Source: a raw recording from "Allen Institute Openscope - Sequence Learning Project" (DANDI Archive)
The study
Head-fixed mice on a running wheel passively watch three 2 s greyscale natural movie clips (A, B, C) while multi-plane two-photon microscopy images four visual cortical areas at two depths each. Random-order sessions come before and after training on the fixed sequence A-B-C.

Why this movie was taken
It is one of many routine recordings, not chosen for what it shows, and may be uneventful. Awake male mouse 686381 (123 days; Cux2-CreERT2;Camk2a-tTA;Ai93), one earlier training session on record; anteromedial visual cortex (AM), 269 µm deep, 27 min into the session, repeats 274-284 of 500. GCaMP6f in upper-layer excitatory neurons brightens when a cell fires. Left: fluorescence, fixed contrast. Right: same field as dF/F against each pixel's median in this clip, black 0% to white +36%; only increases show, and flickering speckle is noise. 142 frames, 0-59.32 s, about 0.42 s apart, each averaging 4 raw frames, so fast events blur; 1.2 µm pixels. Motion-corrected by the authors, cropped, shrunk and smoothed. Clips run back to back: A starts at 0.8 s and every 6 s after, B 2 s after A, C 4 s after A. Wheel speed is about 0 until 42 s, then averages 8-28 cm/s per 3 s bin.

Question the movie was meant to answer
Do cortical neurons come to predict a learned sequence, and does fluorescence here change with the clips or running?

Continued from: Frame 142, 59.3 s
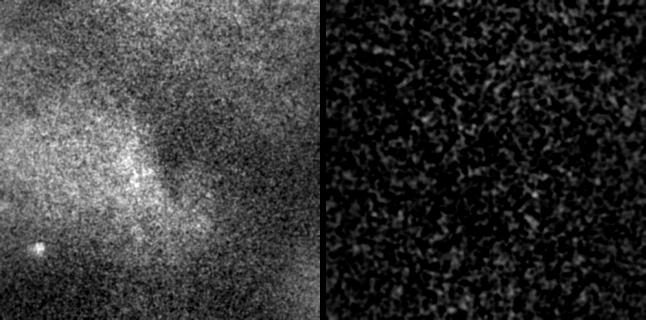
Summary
Excitatory neurons in AM receive visual input largely through other visual areas, and GCaMP6f reports their spiking as brief calcium rises. Two signals appeared here. A diffuse, field-wide signal followed the clips every 6 s: low late in A, raised early in B and early in C, and low again late in both. While the mouse was still it added the same amount of fluorescence to vessel shadow and dim tissue as to labelled tissue, so it is mostly screen light. Other recordings agree: a similar cycle of similar size appears in another area of this mouse and, for B, in random order, it stays flat on a grey screen, and it is nearly absent in one other mouse.

Against this, individual neurons fired sparsely, usually clearing within about a second. A left-edge neuron fired early in clip C, most strongly at 11.4, 17.2 and 53.4 s. From 42 s, as running began, strong transients became frequent. At least four cells, two at the right border, one at the left border and one in the left glow, fired in every A of the running period (43.8-44.2, 49.6-50.5 and 54.7-56.4 s), though in none while the mouse was still. A different group fired in one B at 51.3-52.2 s, with extra diffuse signal concentrated in labelled tissue, so the neuropil was probably active too. Even so, the population was nearly silent at 46.3 s and quiet again by 57.6-59.3 s, with the mouse still running.

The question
On prediction, this movie does not answer. The diffuse signal was low just before B and shows nothing neural there. The repeated cell responses began within a clip, and the rare firing just before a switch (34.5, 54.7 s) could be anticipation, a response to the preceding scenes or spontaneous. With one fixed order and no random-order control here, these cannot be separated.

On the clips, it answers yes for a few cells: one is selective for early C, and at least four repeat in A during running. The field-wide change with the clips is mainly screen light. On running, it answers partly: the A cells and the B group appear only after running starts, so some cells are recruited, although AM activity falls on average with running speed in other recordings, where responses also become more reliable [PMC8967903]. There is one running period, so arousal, time and running cannot be told apart; the field stayed in register, so brain movement is an unlikely cause, though a slight axial shift is not excluded.

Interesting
First, at least four neurons fired in three of three As while running and in none of seven while still, in nearly the same order, about 0.7-1.6 s into A. Running or arousal may gate a scene response. Confidence in the pattern is good, in the cause moderate; comparing all As by wheel speed and pupil size would test it.

Second, the left-edge neuron fired early in C strongly in three, moderately in one and weakly in two of nine full presentations, with no clear response outside C; the cell active at 34.5 s, late in B, is a different one. It appears selective for C's early scenes with low reliability. Tracking its mask through all 500 repeats and the random-order sessions would show whether order matters.

Third, in the B at 51.3-52.2 s several cells and the labelled neuropil rose and fell together, yet the next B was quiet despite running. A brief arousal state or a shared input may have driven them. The rises are convincing, the explanation is a guess; pupil size, wheel speed within the bin and the other planes imaged at the same time could test it.

